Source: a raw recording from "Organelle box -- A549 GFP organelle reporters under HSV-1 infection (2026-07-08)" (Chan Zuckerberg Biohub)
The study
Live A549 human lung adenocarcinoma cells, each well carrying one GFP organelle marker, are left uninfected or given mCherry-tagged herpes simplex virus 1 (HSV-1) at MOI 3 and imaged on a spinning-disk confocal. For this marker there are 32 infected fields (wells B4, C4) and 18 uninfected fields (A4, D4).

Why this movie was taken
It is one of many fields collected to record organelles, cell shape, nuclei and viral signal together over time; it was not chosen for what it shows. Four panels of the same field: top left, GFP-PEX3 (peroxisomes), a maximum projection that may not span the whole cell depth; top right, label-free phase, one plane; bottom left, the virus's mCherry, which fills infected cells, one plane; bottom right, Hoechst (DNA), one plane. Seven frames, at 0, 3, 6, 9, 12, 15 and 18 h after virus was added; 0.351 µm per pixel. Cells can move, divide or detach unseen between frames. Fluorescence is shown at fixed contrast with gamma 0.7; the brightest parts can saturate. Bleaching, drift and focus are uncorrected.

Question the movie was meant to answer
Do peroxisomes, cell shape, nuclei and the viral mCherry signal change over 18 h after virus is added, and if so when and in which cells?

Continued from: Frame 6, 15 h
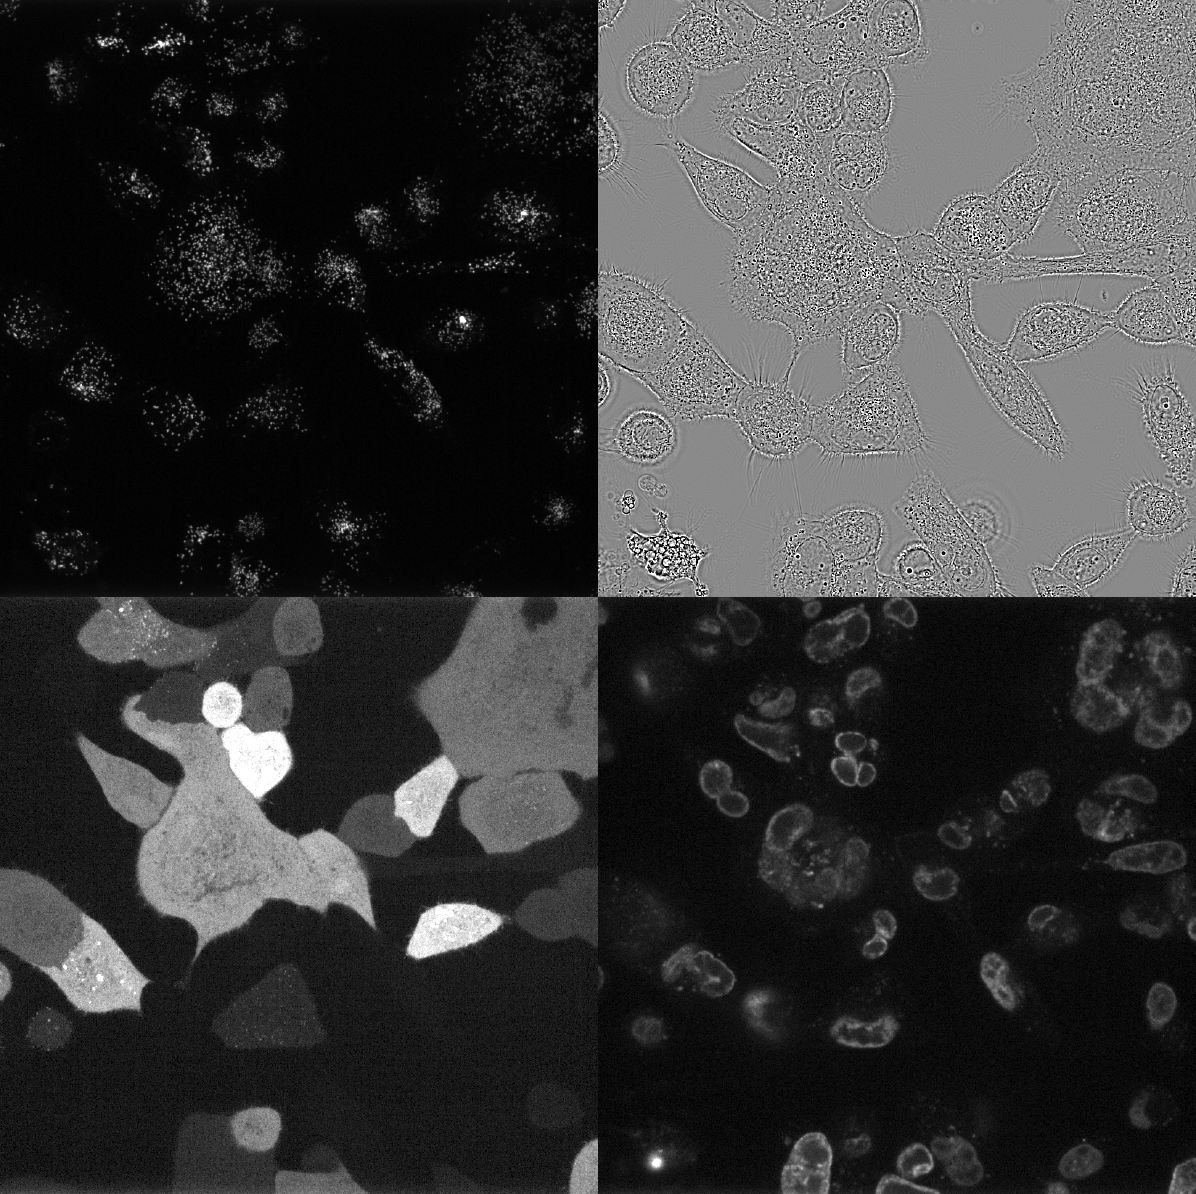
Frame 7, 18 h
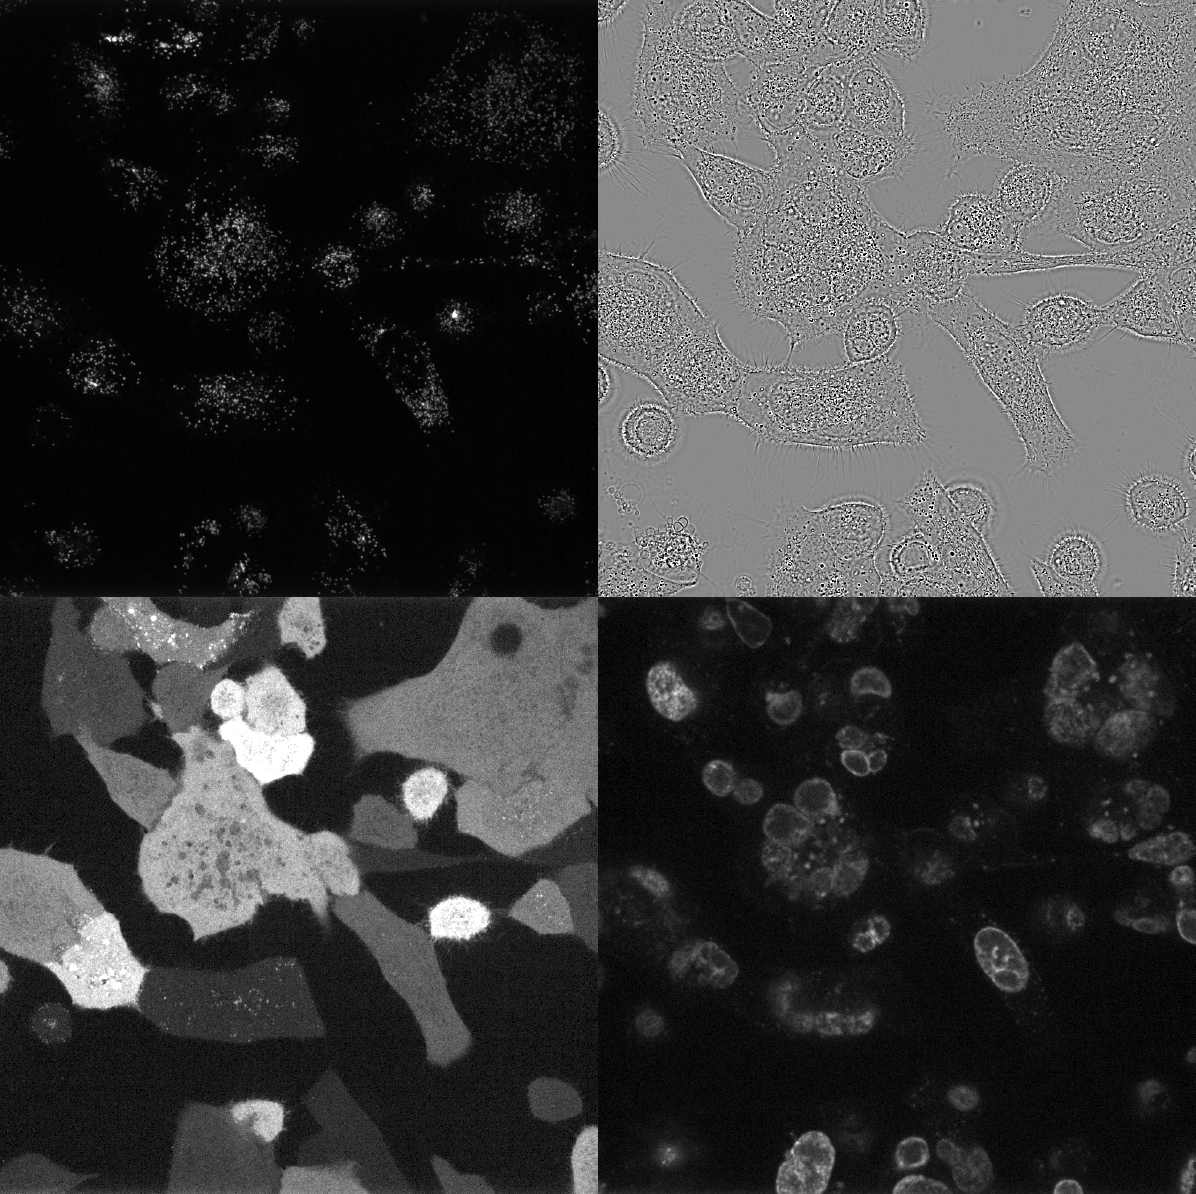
Infection has now reached most cells still in the field, but a few intact ones remain near background. One of these, a small rounded cell below the large syncytium, nevertheless has a rimmed, strand-like nucleus. The spindle cell that showed altered chromatin before mCherry is now positive, with a sharp rim and strands around voids, so the nuclear change did precede detectable reporter there. Near the top of the field, a round cell that was dark has spread and turned faintly positive, showing again that rounding can reverse.

Fusion probably continues. The bright arm has been drawn into the large syncytium: its peroxisome cluster has dispersed and more nuclei have joined the central group. The mCherry step to the spindle-shaped neighbour has gone, though that cell's peroxisomes stay separate. A dim positive cell and its dark neighbour now appear as one broad, evenly faint cell with combined peroxisomes, although overlap or detachment is possible. A dim cell beside the brightest one has jumped in mCherry, through cytoplasm leaking in or fast expression of its own.

The large syncytium has filled with mCherry-excluding holes, probably swollen vacuoles, suggesting membrane stress. Two strongly positive cells have rounded, leaving retraction fibres, probably late cytopathic detachment.

Peroxisomes remain punctate, dispersed in syncytia and still tightly clustered in one rounded cell. Their arrangement follows cell shape and fusion more than mCherry level, and no general increase is evident.

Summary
HSV-1 uses the host nucleus to transcribe and replicate its DNA, while its proteins remodel adhesion, membranes and chromatin. Through 3 h the A549 cells stayed mostly spread, with no mCherry above background. By 6 h many cells had contracted and rounded, Hoechst staining had fallen, one blebbed cell appeared to be dying, and mCherry was just detectable in one or two rounded cells. By 9 h about a dozen cells or merged areas were clearly mCherry-positive, and Hoechst formed rims around dim interiors, as expected when replication compartments displace host chromatin. Signal rose unevenly, reaching most remaining cells by 18 h, whether through delayed first infection, secondary infection or fusion. From 9 h onward cells joined into multinucleated areas, probably through viral glycoproteins, and by 18 h one was full of mCherry-excluding holes. Some contracted cells re-spread, while others rounded late. Peroxisomes stayed punctate, scattering through syncytia, and many early dense clusters loosened.

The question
The movie, read with three uninfected fields, answers much of it. Viral expression is absent at 3 h, barely detectable at 6 h, clear in a subset at 9 h and present in most but not all cells at 18 h. Shape changes by 6 h, mostly before detectable reporter; uninfected sheets stay flat or fill in through 18 h, so the contraction is associated with infection. Fusion is best supported from 15 h. Nuclear rims and voids emerge by 9 h and are widespread at 15–18 h, mainly in positive cells but sometimes before mCherry; chromatin unevenness stays level in the uninfected fields. Abnormal lobes and fragments occur at 0 h and without virus, so they cannot be blamed on infection. Peroxisomes redistribute with shape and fusion. Detected puncta fell by about a quarter from 3 to 18 h and total GFP-PEX3 signal about halved from 0 h, whereas both held or rose without virus. Bleaching alone therefore does not explain the loss, but cell loss, rounding out of the projected depth and reduced GFP-PEX3 cannot be separated, and counts per cell remain uncertain. These few fields are not a replicate comparison.

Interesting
1. Cells contract by 6 h, then some re-spread while mCherry rises. This could mean that early adhesion loss is regulated separately from late cytopathic rounding. Fairly sure of the sequence and its link to infection, unsure of the mechanism. Test: image every few minutes with actin and adhesion markers, comparing mock and UV-inactivated virus.

2. Syncytia share mCherry, mix peroxisomes and gather nuclei, and one later fills with holes. In one neighbour mCherry evened out while its peroxisomes stayed apart, so soluble protein may mix before organelles do. Fusion could pass infection to dark neighbours without released virions. Fairly sure of fusion, unsure of transfer or of the holes' identity. Test: mix cells carrying two cytoplasmic dyes, block glycoprotein B, and label endosomes and ER.

3. Chromatin change and reporter level separate: a spindle cell had altered chromatin before mCherry, a small rounded cell with a rimmed nucleus at 9 h stayed dim through 18 h, and another rounded cell with a strand-like nucleus stayed near background to the end. Some cells may replicate viral DNA but express the reporter poorly, or be failing. Sure of the first order in that spindle cell, low confidence in the mechanism. Test: ICP8 staining, viral-DNA labelling and single-cell late-gene RNA, with a viability dye.

